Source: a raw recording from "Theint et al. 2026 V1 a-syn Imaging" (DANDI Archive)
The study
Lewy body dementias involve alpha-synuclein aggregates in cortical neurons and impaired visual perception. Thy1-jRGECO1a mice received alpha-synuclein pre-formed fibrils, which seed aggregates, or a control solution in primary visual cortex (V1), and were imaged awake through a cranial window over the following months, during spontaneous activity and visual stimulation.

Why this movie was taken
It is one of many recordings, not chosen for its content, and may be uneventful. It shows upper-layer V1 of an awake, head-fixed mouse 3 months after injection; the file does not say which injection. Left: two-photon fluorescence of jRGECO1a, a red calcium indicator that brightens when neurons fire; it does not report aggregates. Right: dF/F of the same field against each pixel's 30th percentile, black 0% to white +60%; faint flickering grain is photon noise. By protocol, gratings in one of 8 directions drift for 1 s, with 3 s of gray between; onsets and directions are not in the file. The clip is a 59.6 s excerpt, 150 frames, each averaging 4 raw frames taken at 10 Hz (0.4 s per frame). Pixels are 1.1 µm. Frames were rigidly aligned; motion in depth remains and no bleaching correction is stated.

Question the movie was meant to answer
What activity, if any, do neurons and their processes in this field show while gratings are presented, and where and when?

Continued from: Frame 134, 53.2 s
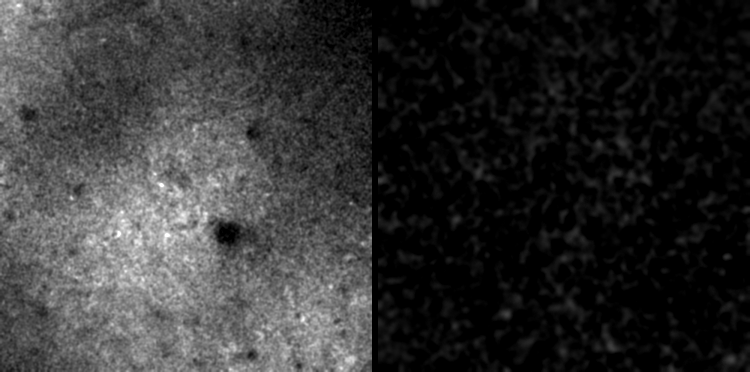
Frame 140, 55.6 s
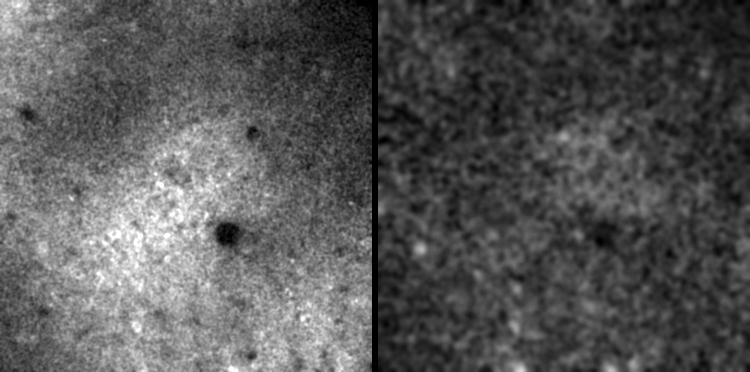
The neuropil stays near baseline until 54.4 s, rises modestly at 54.8 s, falls at 55.2 s, then brightens almost everywhere at 55.6 s, most above and beyond the vessel. Shared input driving calcium into dendrites and axons fits this regional emphasis, and the vessel lumen stays darker than the tissue. A one-frame fall is within the reach of this indicator, whose signal halves in under 0.2 s in related mice, and specks and gaps stay in place through it.

A ring-like soma up and left of the vessel is clear from 54.0 to 54.8 s with only weak dF/F, then fades; modest firing or a small focus change could do this. At 55.2 s, as the neuropil dips, a compact spot left of centre flares for one frame where one did at 4.8 s. At 55.6 s the left-edge neuron of 20.4, 23.6, 32.4, 35.6 and 50.4 s lights up again, together with spots at the lower border. Returns to the same places favour cells firing over chance motion.

The strong rises at 51.6 and 55.6 s lie 4 s apart, as do the lows near 50.4 and 54.4 s. With the earlier cycles, this supports a link to the gratings, although their onsets are unknown.

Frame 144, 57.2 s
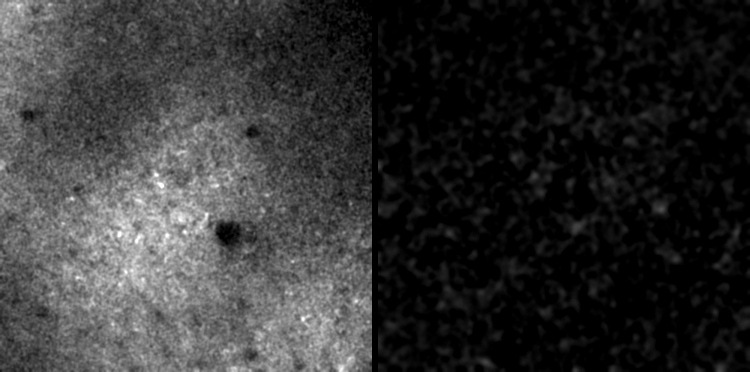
The neuropil flickers twice more: it drops to near baseline almost everywhere at 56.0 s, returns at 56.4 and 56.8 s, then drops again at 57.2 s. Specks up and left of the vessel stay crisp and in place as the haze dims, which suits falling calcium in dendrites and axons better than a shift of the plane. With the fast decay known for Thy1-jRGECO1a mice, the indicator can follow input that stops and restarts within a second, although movement of the animal may contribute unseen.

The left-edge neuron from 55.6 s is back to rest at 56.0 s, as after its earlier flares. At the lower border, one spot fades over two frames, while another vanishes at 56.0 s and reappears at 56.4 s, which two short bursts or a structure moving in and out of the plane could equally produce. A spot beside the vessel brightens at 56.8 s and keeps a weak remnant at 57.2 s; a briefly active process is possible.

Two rises within one 4 s period do not argue against a grating link: a response to the grating and another to its offset, or ongoing activity between them, could both occur.

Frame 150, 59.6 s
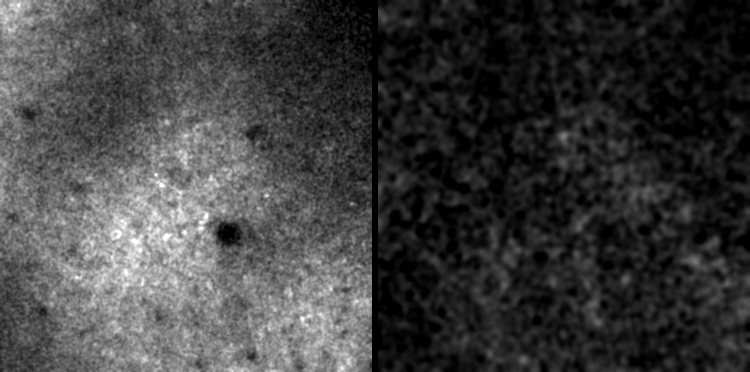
The neuropil recovers more gradually this time. It is nearly silent at 57.6 s, rises from 58.0 s to a broad, modest peak at 58.4 s, fades stepwise through 59.2 s, then rises again at 59.6 s. Shared input that builds and wanes in dendrites and axons would do this. The peak at 58.4 s falls where earlier cycles were low, so this cycle departs from the 4 s pattern, while the new rise at 59.6 s comes 4 s after the one at 55.6 s. The region above and beyond the vessel is only slightly favoured, less than at 50.8 or 55.6 s.

A small soma or process about 40 µm from the vessel, toward the lower border, appears at 58.0 s, peaks at 58.4 s in dF/F and raw fluorescence and falls to a weak trace at 58.8 s. A second, about 20 µm farther, brightens at 59.2 s and dims in place by 59.6 s. This ring-like soma below the vessel also flared at 24.4 s and from 38.8 to 39.2 s, so a brief spike burst in a repeatedly active neuron is likely.

Small changes in the gaps and rings at 59.6 s are within photon noise. Without onsets, the clip ends with no response that can be assigned to a single grating.

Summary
In upper-layer V1, pyramidal neurons receive visual input, fire, and admit calcium, which brightens jRGECO1a in their somata and processes. Over this minute the tissue showed brief, scattered single-cell flares on a restless neuropil signal. The field began quiet (0.0 s), rose broadly at, for example, 8.0, 11.2, 23.2, 35.2 to 35.6, 45.2, 50.8 and 55.6 s, and fell to or below baseline near 22.4, 26.4, 30.4, 34.4, 38.0, 42.0 and 46.0 s. Across the minute these swings follow a 4 s rhythm. Many lasted one frame, which the indicator allows: its signal halves in 0.11 to 0.18 s in anaesthetised V1 of Thy1-jRGECO1a mice (PMC6181368). Specks, somata and dark gaps look the same in dim and bright frames, so depth motion, though possible in small amounts, does not explain the swings. Several neurons flared repeatedly in the same place: near the left edge (20.4, 23.6, 32.4, 35.6, 50.4, 55.6 s), at the lower left (9.2, 29.2, 41.2, 49.6 s), left of the vessel (15.2 to 16.0, 38.8 s), beyond it (11.6, 31.6, 43.2 s) and near the lower-right corner (39.6, 52.0 to 52.4 s). No lasting trend was evident by 59.6 s.

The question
This movie answers it partly. Individual neurons fired brief bursts, mostly one or two frames long and returning at the same sites; the longest lasted from about 44.4 to 46.0 s above the vessel and 44.8 to 47.6 s in the upper right. The neuropil carried shared activity that is probably tied to the gratings: folded on the 4 s protocol cycle it is lowest about 2.0 to 2.8 s into each 4 s of clip time and highest from 3.2 s to 1.2 s of the next, about 13% from trough to peak, which shuffled timing rarely matches (about 1 in 1000). The same rhythm is in another grating recording of this mouse and one of another mouse, but not in this mouse's black-screen recording. Screen light reaching the detector or movement timed to the stimulus cannot be fully excluded, since dark gaps also brighten, about 0.4 times as much as the tissue around them. The response of any one cell to any one grating is not shown: onsets and directions are missing, and single-cell flares were not clearly locked to the cycle. An effect of alpha-synuclein cannot be judged.

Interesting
First, the neuropil follows the stimulus cycle more clearly than the cells do. In other mice, V1 neuropil responds to moving gratings more reliably than neighbouring somata and is coherent over long distances (PMC5519560). Confidence is moderate. Logged onsets, a calcium-independent marker and a shielded-screen control would test it.

Second, a few cells fire repeatedly, often when the neuropil is low, as the left-edge neuron did at 50.4 s. They may be tuned to particular directions or spontaneously active. Confidence is high that the sites repeat, low on the cause. Aligning repeated trials to grating directions would separate these.

Third, the neuropil above and beyond the vessel was favoured at 50.8 to 51.6 s, and less so at 43.2 and 55.6 s. At 51.2 s it stayed raised while the rest fell. This could be a patch of axons and dendrites sharing input, or uneven focus. Confidence is low to moderate. Retinotopic mapping with volumetric imaging would help.

Fourth, some specks up and left of the vessel and at the lower right stay in place from 0.0 to 59.6 s, and remain sharp at 34.0 s as the haze dims. They may be lysosomal indicator deposits, which brighten the resting signal and blunt responses (PMC4846379), or processes seen end-on. Confidence is moderate that they are stable structures, low on identity. LAMP1 staining of the same tissue would test this.

